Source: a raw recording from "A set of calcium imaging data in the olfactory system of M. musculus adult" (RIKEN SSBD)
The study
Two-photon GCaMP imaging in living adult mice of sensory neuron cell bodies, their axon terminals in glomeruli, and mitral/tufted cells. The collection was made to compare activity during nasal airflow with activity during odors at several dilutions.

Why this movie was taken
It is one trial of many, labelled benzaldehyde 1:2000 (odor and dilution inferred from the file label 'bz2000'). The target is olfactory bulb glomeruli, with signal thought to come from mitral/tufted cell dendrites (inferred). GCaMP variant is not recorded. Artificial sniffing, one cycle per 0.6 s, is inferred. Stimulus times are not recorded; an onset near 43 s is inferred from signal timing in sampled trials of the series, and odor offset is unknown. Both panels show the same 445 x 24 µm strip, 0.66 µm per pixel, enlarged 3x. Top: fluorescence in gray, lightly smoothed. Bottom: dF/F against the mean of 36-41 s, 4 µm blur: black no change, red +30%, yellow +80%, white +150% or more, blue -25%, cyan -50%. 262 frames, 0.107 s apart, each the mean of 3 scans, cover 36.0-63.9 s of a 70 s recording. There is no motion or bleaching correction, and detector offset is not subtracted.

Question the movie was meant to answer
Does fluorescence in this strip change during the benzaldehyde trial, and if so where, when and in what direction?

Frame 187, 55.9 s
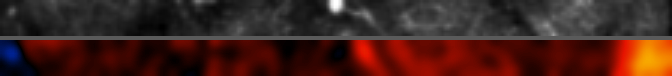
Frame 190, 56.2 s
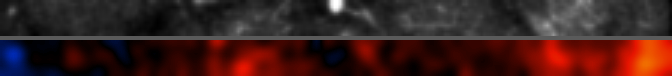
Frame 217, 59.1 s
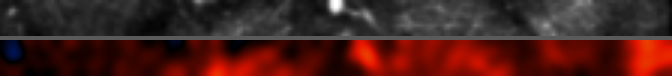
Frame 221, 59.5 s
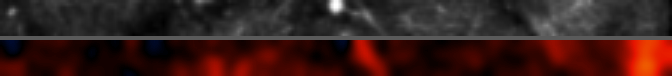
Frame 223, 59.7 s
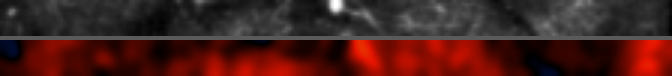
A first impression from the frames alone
Off-response is spread over at least three separated sites and is not confined to one glomerulus. Frames: at 56.2-58.2 s, as the far-end and dimmer tufts fall quiet, a compact patch in the tufts on the bright body's other side reaches about 30% by eye, and its fine structure brightens. The small spot surges at about 57 s. Both coincide with the rise of the brightest neuropil, about 200 µm away. The notes averaged the first site to about 13% and treated the small spot separately. Inference: odor offset may recruit a distributed second population, through shared release from inhibition, interneuron or centrifugal input, or sensory neurons that respond at offset. Weakly and strongly driven sites would then form two complementary ensembles in time. A common axial shift at valve closure could also brighten separated structures together.

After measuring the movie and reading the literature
One clear, two weaker brightenings after smell response
As a mouse's response to a smell collapsed in one trial, one smell-processing patch clearly brightened, while a second patch about 0.2 mm away and a small nearby spot brightened less securely and did not clearly form one group with it.

What cannot be tested comes first: there is one odor trial, no blank valve, no stimulus trace and no depth measurement. The only other movie is an airflow step without odor.

As the benzaldehyde response collapses at about 55.9 s, one of the three named places brightens beyond every null used. The brightest neuropil stays near baseline through the odor, reaches about 36% at 57-58 s, and returns by 60-61 s. Of 165 blocks in the strip, 22 exceed the largest pre-odor increase, 16 of them here and 5 in the tuft or spot. Only 9 exceed the largest increase seen anywhere during the odor, and all 9 are here.

The tuft patch, about 210 um away, steps up by 12 points and stays at 21-25% for some three seconds. That exceeds its own earlier steps (5 and 9), but it was already climbing during the odor and rises no faster than it did then. The small spot is an on-responsive site that dips and then surges; the surge is about twice its swings during odor, but the spot is cut by the strip edge and lies only 25-30 um from the tuft patch. 'At least three separated sites' is therefore narrowed to one secure site and two doubtful neighbours.

Lateral motion explains little. A focus or gain change is harder to dismiss for the tuft: its step map follows plain brightness (r 0.74), and its likeness to airflow-evoked activity disappears once brightness is removed (0.57 to 0.09). Neighbours falling at the same time argue against a uniform shift.

Do they form one ensemble? Evidence is mixed. Against: 17 of 17 rising neuropil blocks follow the sniff in opposite phase to the far-end tuft, and 5 of 5 tuft or spot blocks in phase, in both movies; at airflow onset they move in opposite directions; clustering separates them. For: both main sites reach half-rise at 56.3 s, and slow traces after offset correlate at 0.83-0.89. I favour separate local changes, at about even odds.

Release from inhibition is inference. The neuropil's change at odor onset lies within noise (-0.011), and the tuft patch was not suppressed.

Distributed OFF glomeruli complementary to ON glomeruli in mouse mitral/tufted dendrites are already in print (PMC13066794), as are OFF juxtaglomerular cells (PMC3578271). What is left as possibly new is that off-active sites may have opposite sniff phases, a lead from one strip. The source paper could not be read.

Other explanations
1. Axial shift or focus gain: about 15% overall, about 25% for the tuft patch. Not tested: depth was not measured. For: the tuft's step map follows plain brightness (r 0.74), and after removing brightness its match to the airflow-evoked map falls from 0.57 to 0.09, so that map does not establish activity. The left cell dims 15% during odor and recovers at 56-60 s. Against: neighbours fall at the same moment, and the neuropil map keeps a relation to the airflow-evoked map (partial r -0.76).
2. Lateral motion: under 5%. Fits R2 0.01-0.04; measured offsets predict under 1% at the tuft patch, though up to 5-8% at the edge-cut spot.
3. Tuft rise as a delayed or slow change begun during odor: about 35% for that site. For: early climb, and a rise no faster than during odor. Against: flat trend over 50-55.8 s, excess +0.115.
4. Spot as ongoing fluctuation of an on-responsive element: about 50% for that site. Its surge is twice the odor-period swings but is one event.
5. Common drive (network rebound or centrifugal input) reaching sites of different phase: about 20%; the trace correlations of 0.83-0.89 fit it.
6. Sensory neurons responding at offset, or residual odor: about 10%; not separable in these data.

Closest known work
NEAREST: PMC13066794 (opened, passages and discussion). Same: two-photon imaging of mitral/tufted glomerular dendrites, nearly exclusive and anticorrelated ON and OFF glomerular sets across the dorsal bulb, release from inhibition proposed. Differs: awake, 5 s odors, ten-trial blocks, hundreds of glomeruli. Left as possibly new: opposite sniff phase of off-active sites, which the passages read do not mention.
PMC3578271 (opened, passages): OFF juxtaglomerular cells proved by three stimulus durations; inhibited glomerular neuropil. Differs: synthetic dyes, short pulses.
PMC3610170 (opened, passages): odor offset can give apparent responses through sniff bursts in awake mice. Here the rhythm is fixed near 0.6 s.
PMC8059884 (opened, passages): suppressed mitral/tufted calcium nearly always comes with suppressed glutamate input, a caution against assuming lateral inhibition.
PMC6597857 (opened, passages): inhalation-linked suppression in mitral/tufted cells under artificial inhalation, also to clean air; related to the antiphase neuropil.

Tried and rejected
Corrected on recheck: (a) the brightest neuropil's step is not eight times any baseline swing, only about 2.6 times once decreases are counted; (b) its dip at odor onset is within noise; (c) the tuft map's likeness to airflow activity (r 0.80, late minus baseline) is largely shared brightness, partial r 0.54, and 0.09 for the step itself; (d) the spot's surge does exceed its odor-period swings when measured trough to peak.
PROCESSING: the movie is a mean of 3 scans, blurred by 4 um, colour-coded, compressed, an excerpt of 70 s, without offset subtraction or motion correction. Averaging and blur cannot make a 2 s, site-specific rise, but they round latencies (0.64 s smoothing was added here) and bleed signal between sites 25-30 um apart only weakly. Offset and black level scale percentages: the gray panel exaggerates dark areas (false hot patch at columns 47-54), so the colour panel was used. Places and windows were chosen after seeing the response, which favours the weaker sites; hence the field-wide nulls.
Also rejected: lateral motion, duplicated frames and saturation, bright-body centroid as motion marker (its width changes with the adjoining dendrite), bursts at 59-60 s as off-responses (similar bursts with airflow near 61 s).

